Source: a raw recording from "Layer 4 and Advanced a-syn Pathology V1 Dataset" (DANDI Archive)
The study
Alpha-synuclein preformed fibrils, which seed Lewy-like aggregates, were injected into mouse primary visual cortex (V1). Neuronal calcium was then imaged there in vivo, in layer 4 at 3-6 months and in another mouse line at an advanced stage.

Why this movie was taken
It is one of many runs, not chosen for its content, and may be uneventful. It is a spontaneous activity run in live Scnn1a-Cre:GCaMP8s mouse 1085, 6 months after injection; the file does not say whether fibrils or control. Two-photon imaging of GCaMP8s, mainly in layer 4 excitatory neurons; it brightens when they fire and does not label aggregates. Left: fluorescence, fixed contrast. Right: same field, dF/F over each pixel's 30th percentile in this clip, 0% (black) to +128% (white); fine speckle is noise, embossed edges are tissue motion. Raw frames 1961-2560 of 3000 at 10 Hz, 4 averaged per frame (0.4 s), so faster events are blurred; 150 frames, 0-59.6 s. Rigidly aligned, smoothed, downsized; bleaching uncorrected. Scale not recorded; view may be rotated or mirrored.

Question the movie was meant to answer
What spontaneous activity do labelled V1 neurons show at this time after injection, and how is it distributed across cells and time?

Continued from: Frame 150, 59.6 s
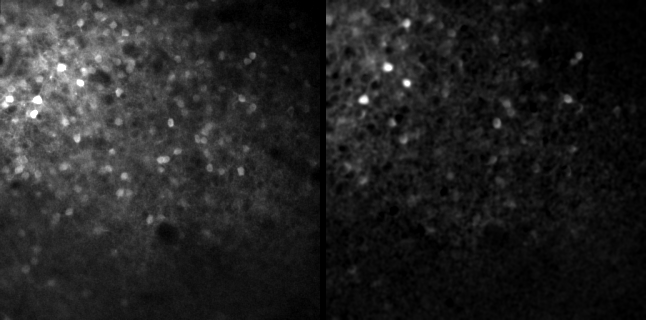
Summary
Layer 4 excitatory neurons receive thalamic and local input, and their spikes admit calcium that GCaMP8s reports. Throughout the minute, strong firing stayed sparse and passed between changing sets of cells. Three neurons dominated from about 5 to 13 s and wound down by 17.6 s; the largest number of cells joined, mostly weakly, at 6.0-6.4 s. A neighbouring pair fired around 18.8 s, and few cells were active until about 22 s. After the dim spell at 24.0 s, a small cluster, then two other neurons, then three widely separated ones took over in turn, to 31.6 s; one of those three stayed at the display's ceiling until about 36 s. By 39.2 s the strongest had weakened while a dozen or so others remained moderately active. Firing then narrowed to one neuron, at or near the ceiling from 42.4 to about 51 s and modest by 56.4 s. A new trio was firing by 59.2 s. A shared signal rose and fell repeatedly within seconds. Vessel-like dark gaps and silent somata followed it, so it cannot be read as axonal and dendritic activity alone.

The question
The movie answers this partly. Spontaneous activity is sparse and staggered: a few neurons are strongly active at once, for less than a second to about 15 s, while most stay near baseline (8.0, 22.8 and 59.6 s). Participation changes, with nearly 40 cells above 40% at 6.0-6.4 s, about 25 at 30.0 s and one dominant cell at 42.4-51.2 s. Strongly active cells can be close together or widely separated. Partial common steps at 3.6 and 28.8 s involve about a tenth of the cells that are ever active, but are largely shared with their surroundings. Beyond them, no volley of most somata appeared. Spike counts, weak events and network-wide synchrony remain unclear because of frame averaging, display saturation, the clip-based baseline and the field-wide brightness swings. With the group unknown, aggregates invisible and no group-matched comparison, the movie cannot show any effect of fibrils.

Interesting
1. Some neurons hold high calcium for many seconds, most clearly at 42.4-51.2 s. Selective input or strong intrinsic excitability could sustain this; slow calcium clearance could also contribute, although the quickest cells here lose over half their signal in 0.4 s. I am fairly confident of the prolonged signal, less so of continuous spiking. Cell-attached recording with imaging, then comparison across groups with aggregate labelling, would test it.

2. The whole field dims and brightens by up to a quarter within about a second, nearly uniformly and including vessel-like gaps, often with no visible tissue motion (41.6 and 45.2 s). Synchronous neuropil activity seen partly as out-of-focus light, blood-volume changes or shifts in depth could cause this. I am confident that it is shared, but not of its cause. Volumetric imaging with a calcium-independent label and pupil and running records would separate these.

3. Neighbours join or hand over firing in sequence, at 18.0-18.8 s and 38.0-39.2 s, suggesting local excitation or staggered common input. My confidence in any connection is low, because across this clip sharp onsets coincide no more than expected by chance once local background is removed. Testing the lags between neighbours over the full session, then stimulating single cells optogenetically, would help.

